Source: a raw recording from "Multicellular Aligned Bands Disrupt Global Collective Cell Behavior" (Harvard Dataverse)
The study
The authors confine primary pig aortic valve interstitial cells to microcontact-printed circular collagen islands, nominally 400 µm across, on polyacrylamide gels of about 20 kPa, and study collective cell behaviour. The cell type is inferred from the paper; the files are unlabelled.

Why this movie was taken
It is one of many untreated islands imaged about daily, in standard medium (DMEM, 10% FBS), to record them over culture days 1-4. Islands 14-1 and 14-2 are crops from one camera field, not two dishes. Grey is 10x phase contrast, about 1 µm per pixel (inferred); no fluorescent marker is shown. The four frames are at 0, 27.4, 50.8 and 80.1 h; the first is about 24 h after seeding. Per the paper, medium was changed every 48 h and a caspase dye (not shown) was added before imaging. The island was relocated and cropped each day, so focus, contrast and position vary; black margins lie outside the camera field. Each frame was divided by its smoothed background and given one fixed contrast. Single cells cannot be followed between frames.

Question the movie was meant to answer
How are the cells on a confined circular island arranged on each day of culture, and does this change over four days?

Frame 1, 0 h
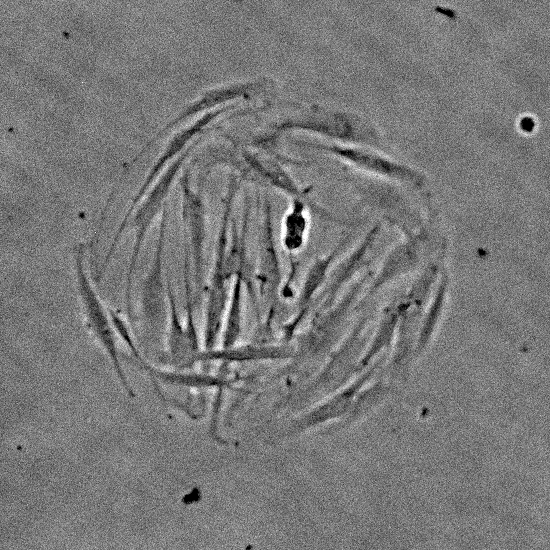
Valve interstitial cells are the fibroblast-like cells that maintain the collagen-rich matrix of the aortic valve. In other work, stiffer gels push pig valve interstitial cells toward a contractile myofibroblast state (PMC9472021), and serum, a source of TGF-β, is thought to favour it too (PMC9205485). Here they can grip only the collagen disc, presumably through integrins, because bare polyacrylamide resists adhesion. Actomyosin tension pulls against the gel and neighbouring cells, so each cell's shape and direction reflect adhesion, crowding and the island's edge. The series asks how these elongated cells arrange themselves under confinement, and whether that arrangement changes as culture continues.

About a day after seeding, the cells have attached, spread and already filled most of the disc. Spindle cells at the rim lie along the boundary, as fibroblasts on other circular islands do early on (PMC8478414), probably because a long cell that cannot cross the edge keeps most adhesion by turning parallel to it. The interior has only local order: one group of slender cells runs side by side across the disc, another lies about 35 degrees oblique to it, and cells near both ends of the first group cross its axis, some almost at right angles. No single direction or complete set of rings has formed. One strongly refractile, two-lobed body about 50 µm long has rounded up and is tethered by a thin strand to a smaller bead. It could be a cell dividing in two, or one dying and beading up; phase contrast alone cannot decide.

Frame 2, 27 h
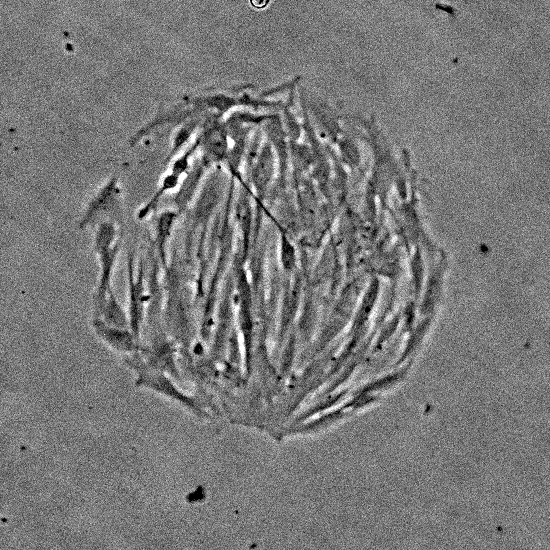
The cells have packed into a denser, more coherent layer. Most slender cells in the interior now share one axis across the disc, while those on the flanks bend along the boundary and converge toward one end. The crosswise cells near that end at 0 h are no longer evident, and the group that lay oblique to the main axis now lies closer to it. Serum-driven division probably added cells, and crowding favours side-by-side packing; sharper focus may exaggerate the density. Elongated cells that align with both neighbours and edge tend toward a two-ended pattern, but only one end has formed: at the opposite end, spindle cells still lie along the rim and cap the tips of the aligned group almost at right angles. One flank next to the rim is patchy, and one thin, taut process crosses its neighbours obliquely.

The margin now has pointed corners joined by straighter stretches, consistent with contractile cells pulling between strong anchorage points. Spindle cells that lined one side of the rim have left a gap, with only strips of cell still holding the edge outside it. Along the inner side of the gap hangs a beaded, strongly refractile strand, probably one or more cells pulling in and rounding up as their grip fails, although debris is possible.

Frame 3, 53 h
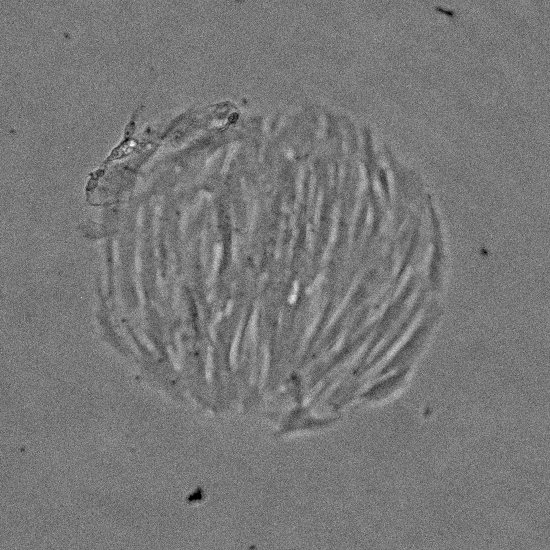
By about 51 h the cells have kept the same main axis and extended it. Slender cells now run side by side through the flank that was patchy at 27 h, and lower down they fan along the boundary toward the same end. The cap of crosswise cells at the opposite end is no longer evident over much of that pole, where slender cells now run out to meet the rim end-on. Persistence of one axis suggests that neighbour contact and edge guidance reinforce each other, probably helped by crowding and actomyosin tension. Softer focus hides cell borders, so density cannot be compared, and the thin oblique process, not visible now, may only be out of focus.

Order still fails at the poles. At the convergent end, a spindle-shaped cell lies along the rim, across the tips of its neighbours, and the margin appears to dip inward beside it; the opposite end lacks a clear focus.

The sharp corner at that opposite end has gone, and the margin there has drawn in by roughly 25 to 30 µm, as if an anchorage had let go. Wrinkled, vesicle-filled material now covers the former gap. It is sharp while the layer is blurred, so it probably sits at another height: perhaps detaching or dying cells, though debris is possible. Just inside it, blurred cells appear to run along the edge, so the gap may already be partly relined.

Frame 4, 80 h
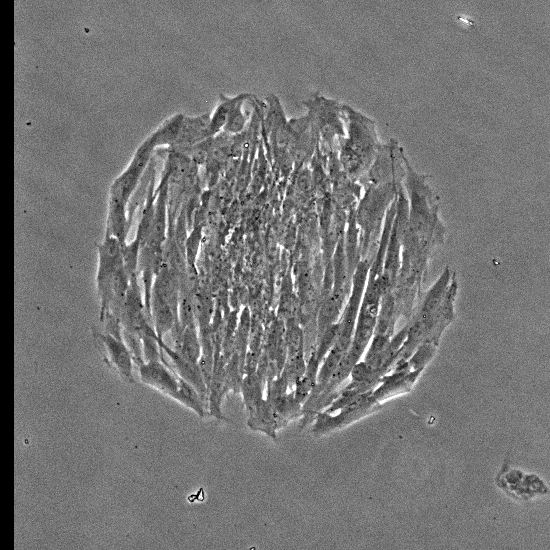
The valve cells have kept one two-ended arrangement into the fourth culture day: tightly packed cells run pole to pole through the middle, and flank cells curve with the boundary. Mixed local directions at 0 h thus gave way by about 27 h to an axis that has since persisted, probably stabilised by crowding and neighbour contact.

The former gap on the flank is now bordered by a long cell lying along the edge, and the wrinkled material there is gone. That fits loosely attached or dying cells lost, perhaps at a medium change, and rim cells respreading, though slit-like spaces remain just inside. The other flank has done the reverse: where a spindle cell lined the rim at about 51 h, a wedge-shaped cleft now cuts into the layer, and the cells below it end in free, pointed tips. That edge cell probably let go or moved.

Both poles remain imperfect. The crosswise cell at the convergent end is no longer evident, and cell tips at each pole flank a concave notch roughly 25 µm deep, as expected where contractile cells pull between anchorage points. The centre is granular, perhaps from vesicles, matrix, debris or overlapping cells; sharper focus prevents calling this new.

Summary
Valve interstitial cells are elongated, contractile and held to a collagen disc, so each cell's direction probably reflects its grip on the gel, pressure from its neighbours and the edge it cannot cross. At 0 h, about a day after seeding, rim cells already followed the boundary, but interior groups ran in different directions, some nearly at right angles. By 27 h the layer looked denser and most interior cells shared one axis (order rose from about 0.5 to 0.8, where 1 is perfect alignment), with flank cells curving toward one end; edge-parallel cells still capped the other. By about 51 h the same axis had spread through a formerly patchy flank and replaced much of that cap, and at 80 h it still ran pole to pole. Crowding, neighbour contact and actomyosin tension probably stabilised it, although none was measured. The margin kept changing: a gap beside one flank at 27 h held wrinkled material at 51 h and was bordered by a long cell at 80 h, while a cleft opened on the opposite flank and notches stood at both poles. Order therefore persisted in the interior while the edge was remodelled.

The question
This movie answers it partly. On the first day the cells are a patchwork: edge-parallel at the rim, mixed inside (0 h). On the second day most share one axis that is focused at one end only (27 h); the pattern is more extensive on the third (51 h) and retained on the fourth (80 h), with imperfect poles. The arrangement does change, and the clearest change falls between 0 and 27 h; later frames mainly show persistence and extension. Complete concentric rings never appear in these frames. Three other untreated islands also went from mixed or edge-following cells to a dominant interior axis, one of them from nearly complete rings, so the trend is not peculiar to this island. Daily frames cannot show how cells reoriented or whether intermediate patterns came and went. Soft focus at 51 h also limits comparison of density and fine order.

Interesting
1. The final axis matches, within a few degrees, the central group of side-by-side cells already present at 0 h. An early aligned patch may seed the whole island's direction. In two other islands the weak early axis also roughly matched the later one, but the ringed island gained an axis with almost none to start from, so a seed may help without being required. The axes differ between islands, which argues against one shared cue from the dish. My confidence is low to moderate. Hourly imaging with labelled nuclei, comparing early and final axes across many islands, would test it.

2. Both poles, where aligned cells meet the edge end-on, have concave notches at 80 h. Contractile cells may concentrate pull there and peel the margin inward. In one other island, large bites opened at both ends of its axis by 51 h. Yet the cleft on the flank here shows that margins also fail away from the poles. The notches are clear; the cause is a guess, and uneven collagen printing could also explain them. Traction force microscopy, collagen labelling and myosin inhibition would separate these.

3. The flank gap seen at 27 h, with a beaded, refractile strand along it, held wrinkled material at about 51 h, and a long edge cell bordered it at 80 h. Neighbours may reoccupy collagen after cells detach or die. I have moderate confidence in the sequence, low in cell death. Continuous imaging with a caspase signal and tracked rim cells would test it.

